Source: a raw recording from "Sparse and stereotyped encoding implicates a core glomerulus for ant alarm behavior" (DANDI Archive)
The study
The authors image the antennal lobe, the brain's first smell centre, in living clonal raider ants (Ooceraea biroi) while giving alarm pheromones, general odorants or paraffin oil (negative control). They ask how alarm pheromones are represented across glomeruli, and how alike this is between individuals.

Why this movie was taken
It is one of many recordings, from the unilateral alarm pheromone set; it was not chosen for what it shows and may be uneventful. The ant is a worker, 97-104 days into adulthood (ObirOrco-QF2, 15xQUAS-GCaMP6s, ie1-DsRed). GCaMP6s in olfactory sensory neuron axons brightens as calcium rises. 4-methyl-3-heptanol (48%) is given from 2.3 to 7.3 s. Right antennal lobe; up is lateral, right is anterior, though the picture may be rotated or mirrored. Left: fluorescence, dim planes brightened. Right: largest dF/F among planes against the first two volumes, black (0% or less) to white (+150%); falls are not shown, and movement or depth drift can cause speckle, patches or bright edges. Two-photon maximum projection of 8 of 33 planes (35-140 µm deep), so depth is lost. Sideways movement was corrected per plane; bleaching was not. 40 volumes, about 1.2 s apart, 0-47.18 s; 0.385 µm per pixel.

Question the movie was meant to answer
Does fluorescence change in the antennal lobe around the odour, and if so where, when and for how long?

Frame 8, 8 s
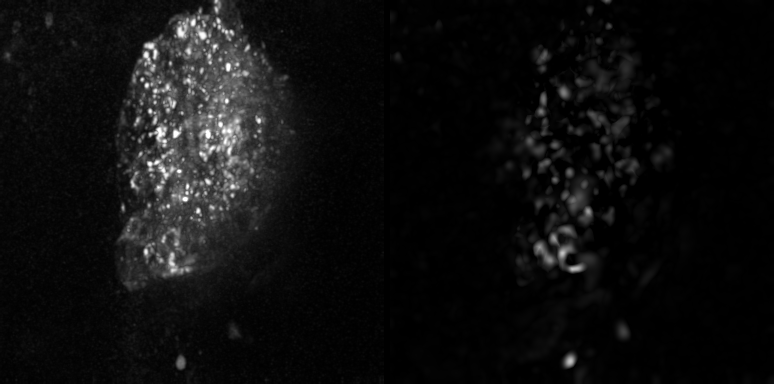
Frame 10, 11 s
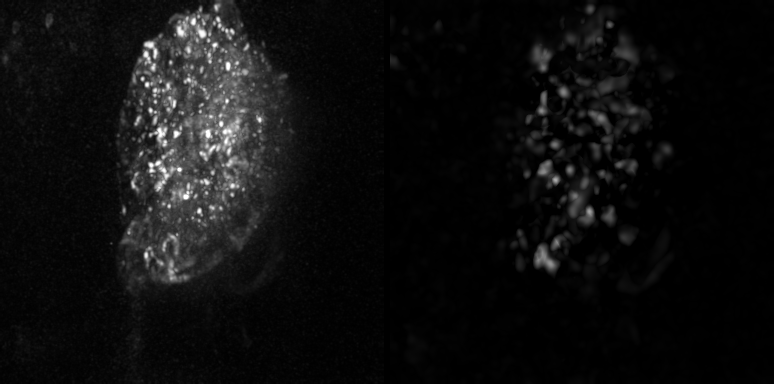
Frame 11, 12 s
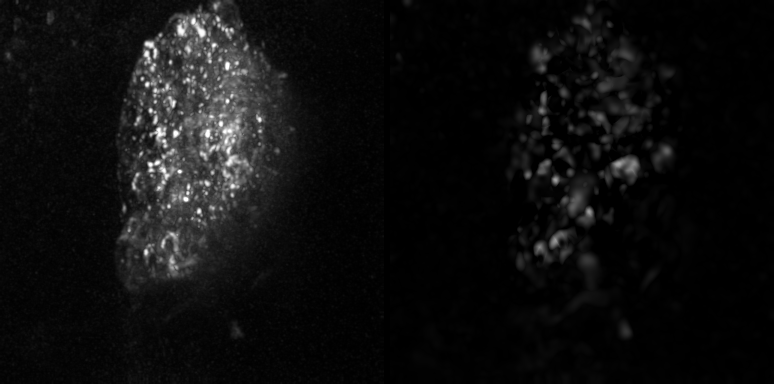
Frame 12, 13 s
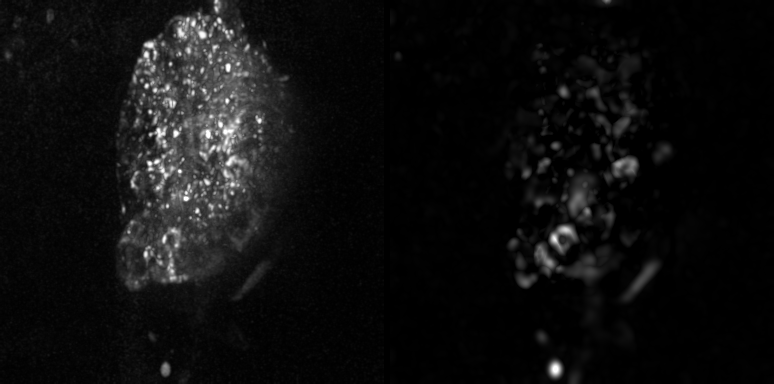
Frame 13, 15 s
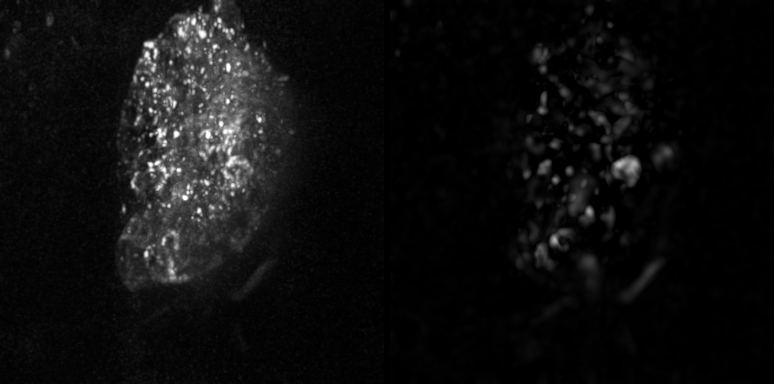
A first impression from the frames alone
One glomerulus responds late, peaks about 11 s after the nominal pulse end, and lasts about 25 s. The frames show a fixed, rounded unit that starts at 8 s, peaks at 18 s (about 79% dF/F in the notes) and reaches baseline near 33 s, while nearby puncta keep their places. GCaMP6s kinetics alone would not delay the peak by 11 s. Slow vapour arrival, odour lingering at the antenna, prolonged receptor firing or slow presynaptic calcium clearance are inferred causes. The notes report the same delay in this ant's other recording and in other ants, which makes a delivery delay likely but does not explain the long rise. A long alarm signal at the sensory terminals could help sustain alarm behaviour (a guess).

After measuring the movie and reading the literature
Late, long alarm-odour response in one ant glomerulus
One smell unit in this ant's brain brightens late and for many seconds after a 5-second alarm odour, and it does so in all four recordings of this odour that were checked, but other responding units start at about the same late time, so a delay in odour delivery is the likeliest reason for the lateness, while the cause of the slow peak and long tail is untested.

Untested first: nobody measured vapour at the antenna in what I could read, and no paraffin oil movie was available, so causes are inferred.

One compact unit in the anterior-middle antennal lobe responds to 4-methyl-3-heptanol. It is absent until 7.3 s, appears at 8.5 s as a fixed ring in raw fluorescence, climbs to 75% dF/F and is near baseline by 33 s. No other place in the lobe has a larger early rise. The right panel is a maximum over planes and could mislead, but the left panel gives the same onset.

A similarly placed unit does this in 4 of 4 recordings of this odour, from 3 ants. Smoothed peaks fall at 14.5-16.9 s. A late, broad peak is therefore real. The 18.1 s maximum here is not exact: the unit is at 90% by 12.0 s, the plateau is jagged, and its flicker is shared with a neighbouring site, suggesting depth movement. The 25 s duration is not stable either: in the same ant's other trial it is still at 59% of peak at 32.7 s.

The late start is not special to this unit. An automatic search found 18 transient sites in the four recordings; 13 reach half-maximum at 7.3-10 s. The five exceptions were already rising beforehand, as drift does. Of the clean sites within the lobe, 10 of 10 fall at 8.0-9.9 s, and a planted earlier response was recovered. The 12% ketone movie does not show such a cluster: 0 of 9 sites fall in that window. A common start points to the apparatus (inference), and the laboratory's later paper describes a 3 s switching delay and a late peak window.

Delay does not explain everything. A delayed 5 s pulse should peak near 12-13 s, and the unit peaks later in 4 of 4 recordings; free fits want 8-11 s of drive. Starts also differ by up to 2.2 s within one ant. Lingering vapour from a 48% source, indicator saturation, or prolonged firing could each do this. Unit-specific kinetics are hinted at: in rec_15993090 the side unit peaks 6.0 s after the posterior one (90% range 2.4-8.5). The main unit is later than a non-side companion in 4 of 4 recordings, but clearly so in only 1, and is not clearly later than the side unit in any of 3.

The nearest paper opened, PMC11265976, indicates time series from this dataset's age group are already plotted, and calcium outlasting odour is known in ants and flies. No link to sustained alarm behaviour is shown. It is a real, ordinary response with a delivery-like delay and a tail of unknown cause.

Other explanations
1. Unit-specific prolonged firing or slow presynaptic calcium clearance as main cause of peak and tail: about 25%. For: in rec_15993090 the side unit peaks 6.0 s after the posterior one (90% range 2.4-8.5). The main unit peaks later than the non-side companion in 4 of 4 recordings with one (median 2.4-3.6 s), but the 90% range excludes zero in only 1 of 4; three touch zero. Against: versus the side unit it is not clearly later in 0 of 3 recordings' favour (median +2.4, 0.0, -2.4 s; none exclusively positive). Higher affinity or indicator saturation under slowly clearing odour gives the same differences.
2. Drift or depth motion makes the whole signal: under 5%. Same place and start in 4 of 4 recordings; planted-signal control works.
3. Motion sets the exact 18.1 s maximum and the abrupt 75-to-32% fall in this file: about 60%. For: flicker shared with neighbour (r=0.73; 0.87 in other trial), smooth slow decay elsewhere. Against: smoothed peaks at 14.5-16.9 s in 4 of 4 recordings; an outside-lobe motion index failed (r=0.27, -0.28); in-plane shift at most 0.4 px.
4. Clock difference: caption 2.3-7.3 s, record 3 s then 5 s; explains about 0.7 s.
5. Air-switch or vehicle response: about 5%, untested here; sister paper says constant baseline to paraffin oil was confirmed.
6. Display product: the right panel is a maximum over 8 planes, so it can jump between planes and overstate rises; about 5% for the event, since the left panel gives the same onset in this movie and within one volume in the others with a measurable onset.

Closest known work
NEAREST: PMC11265976 (opened): same group, line, indicator and odours; caption indicates alarm-odour time series from this dataset's age group; analysis windows imply late responses; slow decline discussed only for 3-hexanone in PG_b of old ants. What is left as new: at most the measured timing differences between units within one ant, clear in one pair.
PMC2841603 (opened): Camponotus projection neurons; maxima sometimes several hundred ms after a 1 s odour, return over several seconds, sometimes prolonged. Differs: other ant, general odours, second-order neurons, far shorter lag.
PMC5960692 (opened): fly sensory-axon calcium outlasts detector-checked odour pulses, odour-specifically; most positive responses fall quickly. Differs: fly, general odours, GCaMP1.3.
PMC3499765 (opened): receptor-dependent dynamics in fly sensory neurons. Differs: spikes, pulses up to 2 s.
PMC11449909 (abstract only): moth receptor duration coding with sharp pulses.

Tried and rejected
Script error in a check, rerun in a check. Outside-lobe motion index uninformative. Correlation-template ranking: sixth or thirty-fourth of 1,081 windows by template, less specific than amplitude. The 'mid' site never decays and was not used. In rec_15996060 the automatic search gave 9 sites, 2 before 7.3 s and 7 after 10 s, none between; many of the late ones carry a high pre-response level, and this movie has movement, so it does not support a shared start. rec_15996852: 2 sites, both early, both drift-like. One 'site' in rec_16000878 lies at the image edge and is not a glomerulus. Left-panel onset could not be measured for the side unit of rec_15997215 and the upper unit of rec_15996060. Display saturation reached 34% of pixels in rec_16000878 and 21% in rec_15997215, so their plateaus were checked in the left panel.

